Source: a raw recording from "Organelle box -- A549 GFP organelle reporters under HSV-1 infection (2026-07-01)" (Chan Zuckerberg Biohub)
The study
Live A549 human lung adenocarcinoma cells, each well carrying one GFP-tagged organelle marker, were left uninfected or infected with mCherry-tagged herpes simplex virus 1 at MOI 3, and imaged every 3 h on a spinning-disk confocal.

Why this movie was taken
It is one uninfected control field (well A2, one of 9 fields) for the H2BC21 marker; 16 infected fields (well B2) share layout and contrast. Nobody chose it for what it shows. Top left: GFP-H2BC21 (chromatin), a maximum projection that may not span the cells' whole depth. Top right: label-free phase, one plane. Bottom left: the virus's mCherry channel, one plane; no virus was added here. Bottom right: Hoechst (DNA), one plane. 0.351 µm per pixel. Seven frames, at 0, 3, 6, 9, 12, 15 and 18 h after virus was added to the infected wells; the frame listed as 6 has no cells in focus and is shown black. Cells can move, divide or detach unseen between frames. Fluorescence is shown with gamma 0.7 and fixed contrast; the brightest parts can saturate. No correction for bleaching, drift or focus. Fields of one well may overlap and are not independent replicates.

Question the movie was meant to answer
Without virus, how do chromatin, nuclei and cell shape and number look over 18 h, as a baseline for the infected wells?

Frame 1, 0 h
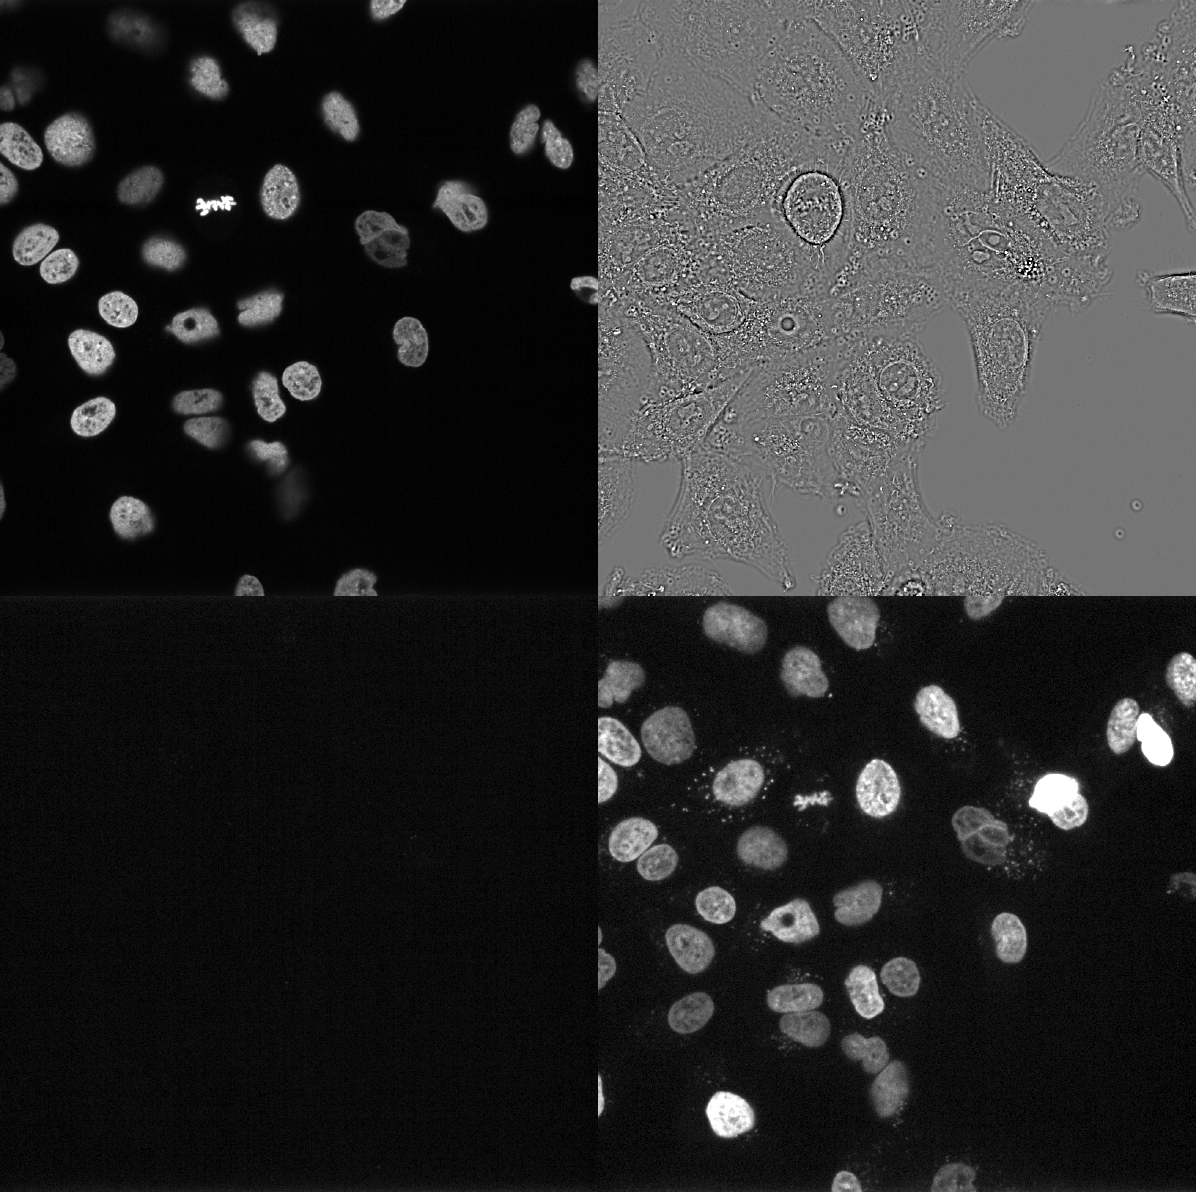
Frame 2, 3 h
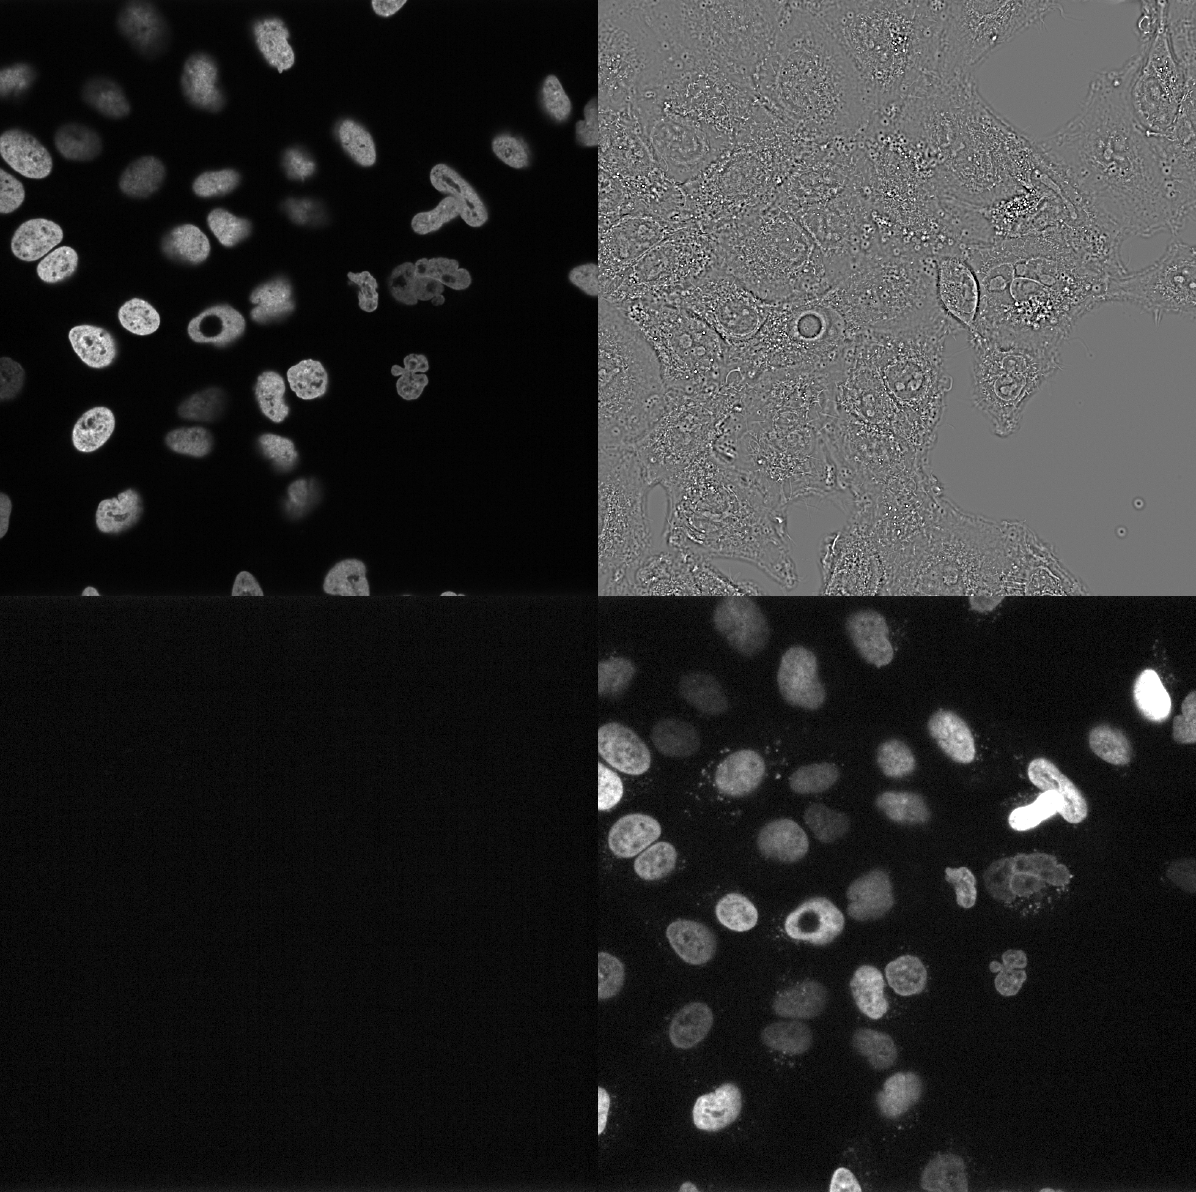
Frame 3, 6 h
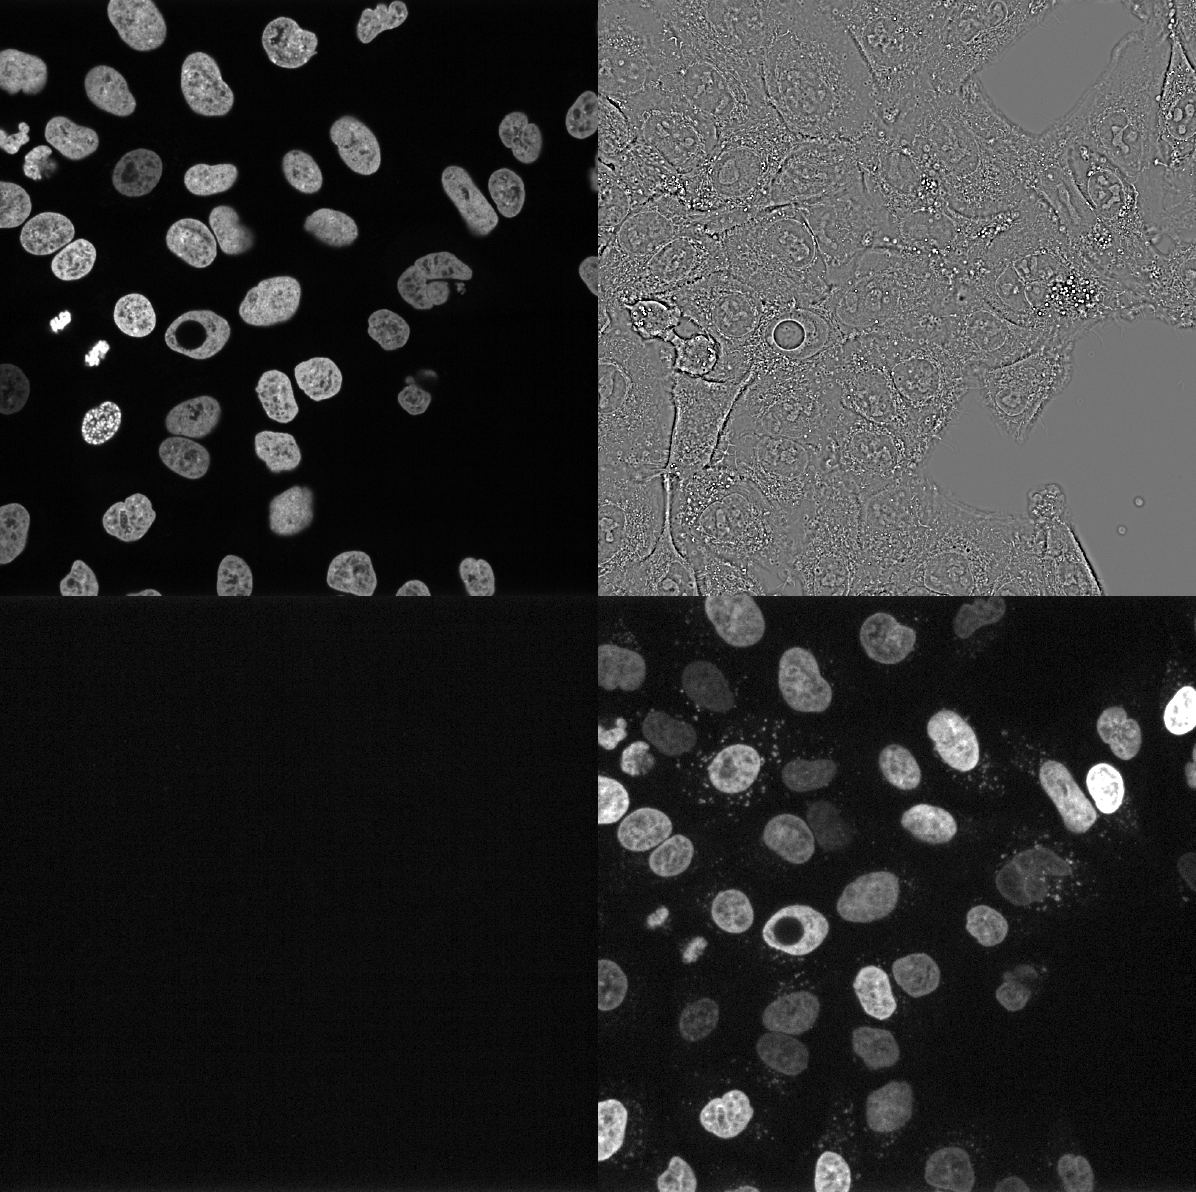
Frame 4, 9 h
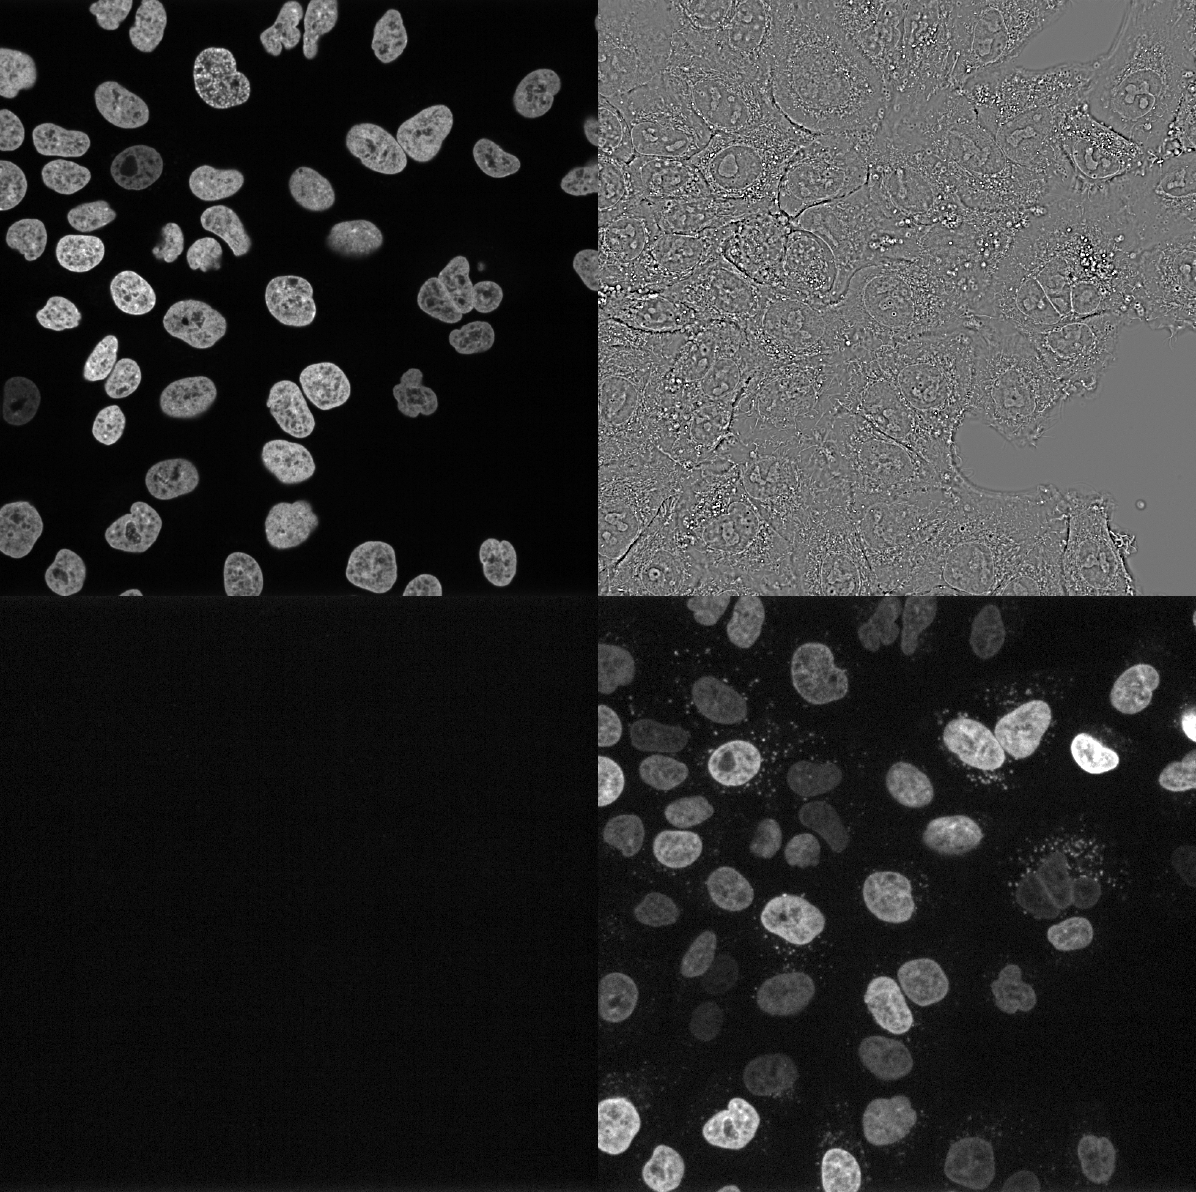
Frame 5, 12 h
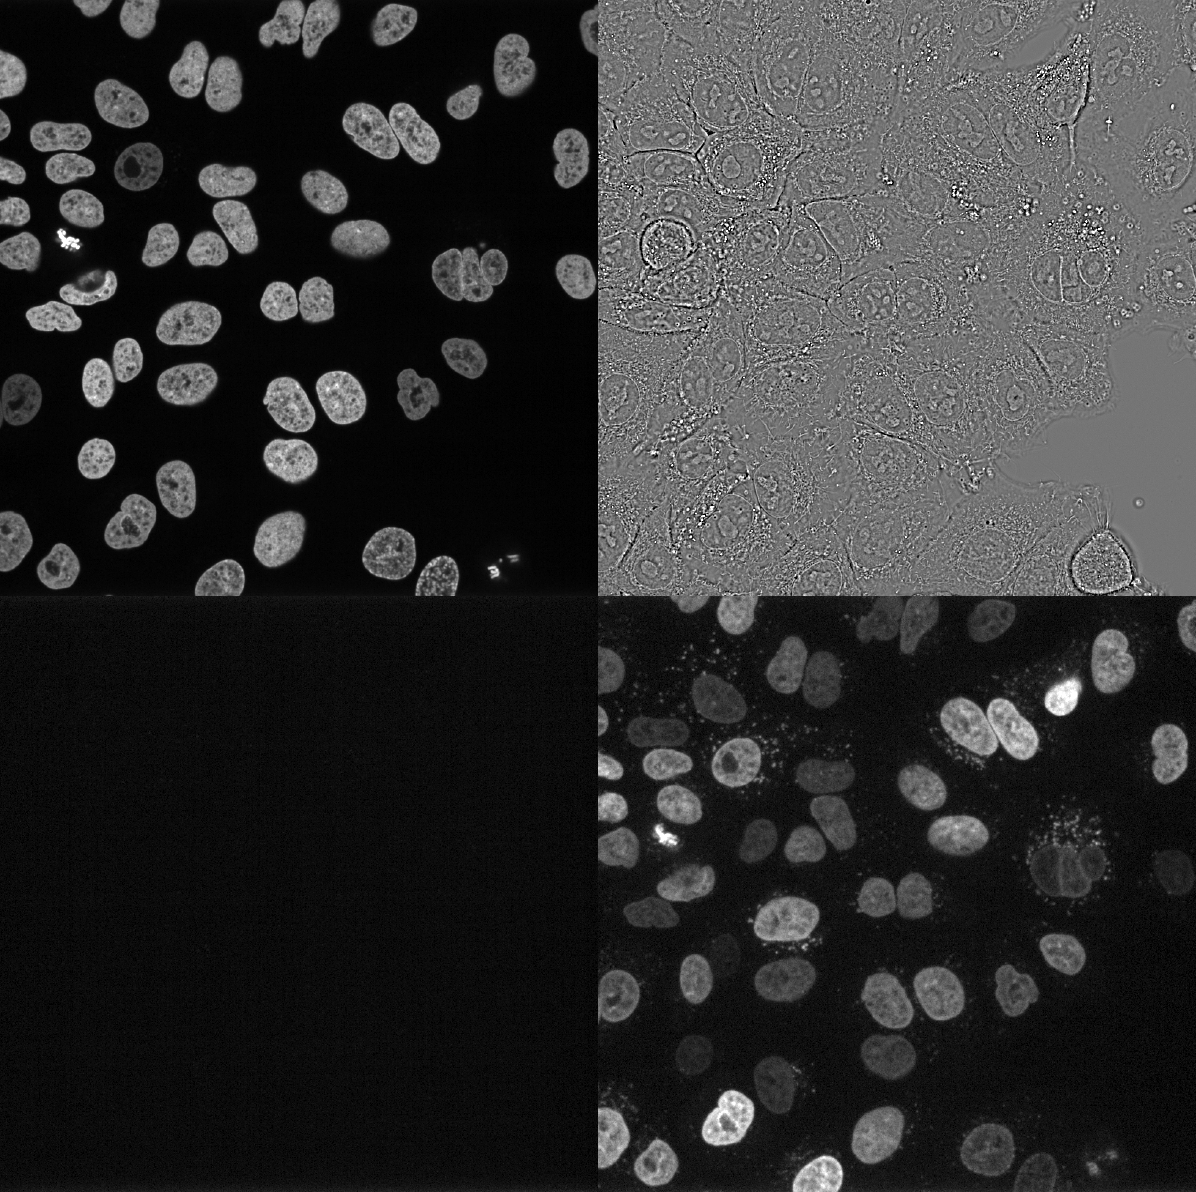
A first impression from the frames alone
A cell whose nucleus was hollowed by a large vacuole-like body recovers and probably enters mitosis. Seen: the chromatin hole widens at 0, 3 and 6 h with a matching round body in phase. Both are gone at 9 h, leaving a fold or small dark spot. The nucleus stays in place through 12 h, with Hoechst specks around it. At 18 h a metaphase plate, also ringed by Hoechst specks, sits almost exactly there, while the neighbour just below is still in interphase. Inference: this is the same cell, so severe nuclear displacement was reversible and did not permanently block the cycle. The notes describe the recovery but not the later mitosis. This matters as a baseline because hollow chromatin could be mistaken for infection or damage. The body's identity (macropinosome, swollen lysosome, digested engulfed material) and how it disappeared are unknown.

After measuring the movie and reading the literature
Cell with a holed nucleus recovers, probably divides
In one uninfected lung cancer cell, a round smooth body grew to about 10 micrometres where the nucleus showed a clean hole, and both were gone 3 hours later; at 18 hours what is probably the same cell had lined up its chromosomes to divide.

What cannot be tested here comes first: the body's membrane, whether the hole runs through the nucleus, and whether the cell finished dividing. There is no z information in these movies, no endocytic or envelope marker, and no usable 15 h frame.

In 1 cell of this uninfected field the chromatin has a round hole at 0, 3 and 6 h. It matches in GFP-H2BC21 and Hoechst to within 1 px and is concentric with a sharp phase ring that widens from 4.2 to 7.7 to 9.8 µm. GFP in the hole at 6 h is about 1% of the rim, and chromatin surrounds it in all directions. At 9 h only a small dark spot remains and at 12 h the nucleus is full. A partial-depth projection could turn a deep indentation into an apparent hole, but not create the phase body.

At 18 h a metaphase plate in a rounded cell lies 28 px (10 µm) from the last position. It is probably the same cell (about 88%), because no other unassigned nucleus is near. Three measurements weaken this. The plate matches within 5 px only if the nearest neighbour alone sets the drift; with 3 or 5 neighbours the residual is 21-22 px, ordinary for this field. The cell's Hoechst/GFP ratio ranks only 19 of 57 at 12 h. As many Hoechst specks surround 10 of 36 interior nuclei at 12 h. So the first reader's "same cell" rests on position and exclusion, not on its specks.

The nuclear hole with a body recurred in 0 of 5 other movies. A related body grew beside, not through, a nucleus in 1 of 3 other control fields and was gone when a mitotic pair stood there. This suggests that such bodies can be lost by dividing cells; it is not a replicate. Small bodies may be missed.

Hollow nuclei are common in the 2 infected fields opened, with more residual Hoechst in the detected hollows (0.33-0.70 of rim, against 0.10-0.18 here), marginated GFP and no smooth sphere in the examples viewed. In these movies phase plus Hoechst separates the two; no wider rule was tested.

The likeliest cause is a swollen macropinosome or endolysosome that emptied (about 55%, untested). Pinosomes moving to the nucleus and vanishing are known (PMC8261248), and transient vacuolization is described in an A549 paper (PMC9267113). Late entosis and a nuclear-envelope vacuole (PMC7917763) remain possible. No paper accompanies the record. What is left as new is one cell in which an encircled vacuole vanished, the nucleus closed, and mitosis probably followed. The archive's 3D stacks are the next test.

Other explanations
1. The 18 h plate is another cell: about 12%. For: 6 h gap; robust drift correction leaves 21-22 px; Hoechst and specks not specific. Against: no unassigned nucleus nearby that could be the original.
2. Body above or below the nucleus, in another plane or cell: about 7%. Against: near-empty hole in the GFP projection and in single-plane Hoechst, closed rim, concentric growth. The projection may not span full depth.
3. Late entosis or engulfed material: about 15%. For: entotic vacuoles deform host nuclei. Against: no inner DNA seen; the body grew from 0 to 6 h.
4. Vacuole of the nuclear envelope or inside the nucleus, possibly light or Hoechst related: about 20%. For: chromatin encloses the hole. Against: the field_A_2_3 body is outside the nucleus. Untested for lack of a marker or dose control.
5. Nucleolus: under 2%. A nucleolar hole in this field keeps 21-23% GFP and 32-37% Hoechst and looks different in phase.
6. HSV-1 compartment: under 1%; uninfected well, no mCherry standing out, different look.
7. Focus change hid the body at 9 h: under 5%; the hole closed in GFP and Hoechst too.

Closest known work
Nearest: PMC8261248 (opened), a review: pinosomes fuse, move to the neighbourhood of the nucleus, shrink and disappear. Left as new: a closed hole in the chromatin around one large body, its closing, and probable mitotic entry of the same cell, in 1 cell.
PMC9267113 (opened): drug-induced methuosis in A549; says vacuolization can be transient or irreversible. Differs: drug, many vacuoles, death.
PMC7917763 (opened): large nucleus-associated vacuoles after plant extract plus light, called rare; lamin A/C at the junction. Differs: toxic extract; no recovery or division found in the passages read.
PMC5624876 (opened): entosis pushes the host nucleus to the periphery as a crescent. Differs: a cell inside; not a closed ring.
PMC9203271 (opened, a check, but the passage returned was not on this point; abstract): osmotic macropinosome shrinkage. Differs: macrophages.
Donut-shaped nuclei after farnesyltransferase inhibition: recalled lead only; not found by search.

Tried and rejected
Went against my first reading: the 5 px drift-corrected match is not robust (21-22 px with 3 or 5 neighbours); Hoechst/GFP and Hoechst specks do not single out this cell; so identity was lowered from 93% to 88%.
First hole detector missed the known hole; its negative was discarded. The second finds it at 0, 3 and 6 h; its 'phase ring' flag is unspecific and was not used.
The phase template, built from the main 3 h body (so not independent there), gave 4 hits above 0.55 in 36 frames: main at 0, 3, 6 h and field_A_2_3 at 3 h. It missed the small oval 0 h body in that field, so small bodies are undercounted.
Global phase correlation was unstable. Integrated Hoechst as DNA content was rejected: single plane, gamma, saturation.
A crescent nucleus beside a mitotic cell at 12 h has no such smooth body.
ARTEFACT CHECK: gamma and black level can make a faint floor look empty, and a partial-depth maximum projection can miss chromatin above or below, making a deep indentation look like a hole. They cannot make the concentric phase body, or its growth and loss. Selection: the cell was picked because it is striking, so no rate follows.

